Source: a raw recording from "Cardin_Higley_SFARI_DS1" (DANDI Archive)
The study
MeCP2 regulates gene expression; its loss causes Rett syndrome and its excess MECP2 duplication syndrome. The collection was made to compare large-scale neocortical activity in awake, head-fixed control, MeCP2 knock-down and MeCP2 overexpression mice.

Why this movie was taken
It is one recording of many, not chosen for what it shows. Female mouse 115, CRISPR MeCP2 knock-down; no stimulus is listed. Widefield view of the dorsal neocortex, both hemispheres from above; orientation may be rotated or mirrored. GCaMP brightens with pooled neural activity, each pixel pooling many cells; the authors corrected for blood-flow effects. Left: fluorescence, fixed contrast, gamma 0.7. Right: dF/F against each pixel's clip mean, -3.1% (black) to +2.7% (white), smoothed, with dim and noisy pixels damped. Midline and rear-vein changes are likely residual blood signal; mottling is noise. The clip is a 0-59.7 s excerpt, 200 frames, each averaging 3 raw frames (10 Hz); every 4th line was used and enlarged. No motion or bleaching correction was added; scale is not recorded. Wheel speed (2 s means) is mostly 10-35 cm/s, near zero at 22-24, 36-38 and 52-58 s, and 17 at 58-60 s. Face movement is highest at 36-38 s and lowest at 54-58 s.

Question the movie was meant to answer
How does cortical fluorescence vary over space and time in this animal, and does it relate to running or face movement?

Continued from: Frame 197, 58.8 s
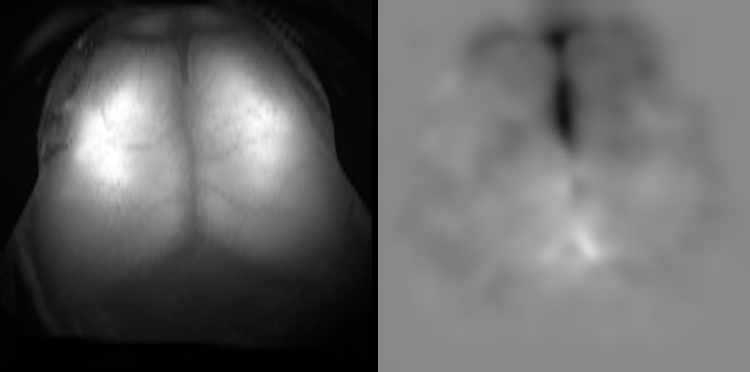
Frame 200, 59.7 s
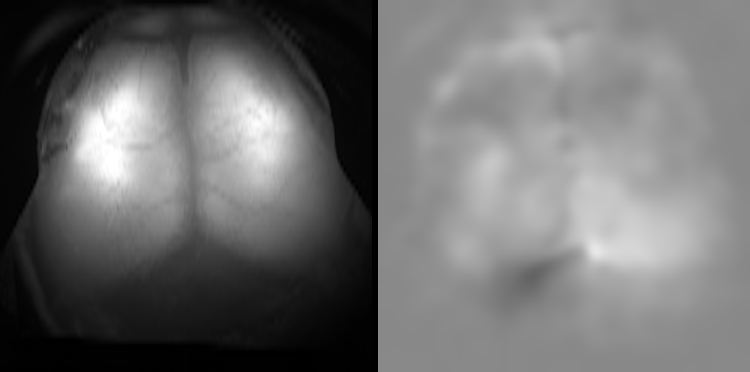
Posterior and mid-cortex of both hemispheres activate as running resumes, building until 59.4 s and then becoming slightly lopsided. In other mice, spontaneous running starts with widespread cortical activation [PMC10120783]; here frontal cortex lags near its average. Cortex keeps rising as the confluence dims between 59.1 and 59.4 s, so this part is less readily explained by the vein signal. The formerly depressed pair reaches about +0.7 to +1% at 59.4 s, slightly above the cortical average, as returning limb input would predict.

By 59.7 s one hemisphere keeps a broad posterior elevation, while the other mainly retains a mid-lateral patch. The transverse sinus is dark on that side and bright on the opposite side. The vessels stay in place, so unequal venous filling on the two sides, with its light spreading into nearby cortex, is likelier than sideways brain movement, and the asymmetry is unsafe to read as neuronal. The anterior sinus has nearly normalised.

Across the clip, restarts and pauses accompany cortical changes, but similar swings occur during running, so wheel speed alone does not explain them.

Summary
In this awake mouse, firing and synaptic input raise calcium in GCaMP-expressing cortical neurons, and shared thalamic, callosal or neuromodulatory drive could coordinate the two hemispheres. The hemispheres mostly rose and fell together, including during listed running (for example the rises at 0.6, 9.9, 19.8 and 28.2 s and the dips at 7.5, 46.2 and 50.4 s). Paired mid-cortical regions, probably limb somatosensory and neighbouring motor cortex, lost signal in the first pause (22.8-24.3 s), for longer in the third (52.8-58.5 s), and briefly during running (31.8-32.4 s). Similar regions rose as the facially active second pause began (36.6-37.2 s) and during running (42.6-42.9 and 48.6-49.8 s). Broad rises accompanied the restarts at 24.6 s and 58.8-59.4 s, but not clearly the one near 38 s. The sinus and confluence often flipped within 0.3 s, yet the vessels did not shift sideways in raw fluorescence. Residual venous blood signal therefore probably contaminates the medial and posterior signal; movement in depth cannot be excluded.

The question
Partly. Fluorescence varies on two scales: swings shared by both hemispheres, lasting from under a second to a few seconds, and paired mid-cortical changes that can outlast vein changes. Across 2 s bins the pair correlates with running (r = 0.53) and face movement (0.74), but leaving out 22-24 and 52-60 s drops these to -0.13 and 0.23. The relation is therefore carried mainly by two still periods, and comparable swings during running (28.2, 32.1, 46.2, 50.4 s) show that wheel speed alone does not explain them. The anterior sinus follows running far better (0.88; 0.84 without those periods), so the strongest running signal is probably vascular. Face movement may matter, since mid-cortex rose at its peak and was low at its minimum (54-57.9 s), but each occurred once, and cortex had already fallen below average by 37.8 s. Two-second behaviour averages, three pauses and residual blood signal prevent firm coupling or timing. Without matched controls, nothing can be attributed to MeCP2.

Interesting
First, mid-cortex fell in two pauses but rose as the facially active one began. Facial or postural movement, rather than stopping, may set sensorimotor activity. Running raises blood volume in limb somatosensory cortex in other mice [PMC6893036], which should dim rather than brighten it, so uncorrected volume does not readily explain the deficits at rest. My confidence is low to moderate; frame-rate face and limb tracking across many pauses, with a regression separating each, would test it.

Second, mid-cortical activation overlapped deep venous darkening at 37.2, 42.9 and 48.6 s, but the cortical rise began first each time, by roughly 0.3 to 0.6 s. The pairing is not specific: the pair was clearly raised in only about half of the deep confluence darkenings before the long pause. Venous darkening is thus unlikely to create the activation, with moderate confidence; a calcium-insensitive fluorophore would test what remains, since even GFP brightens at running onset in other mice [PMC12119086].

Third, posterior cortex was often unequal between hemispheres, tending to be lower on the side where the transverse sinus was darker (clearest at 35.7-36.0 s; also 59.7 s). This asymmetry does not follow sideways displacement, which is negligible here, so unequal venous filling is likelier than brain shift or lateralised visual activity, with moderate confidence. Masking the veins and modelling their light spread should abolish it if so; a surviving difference would favour neurons.

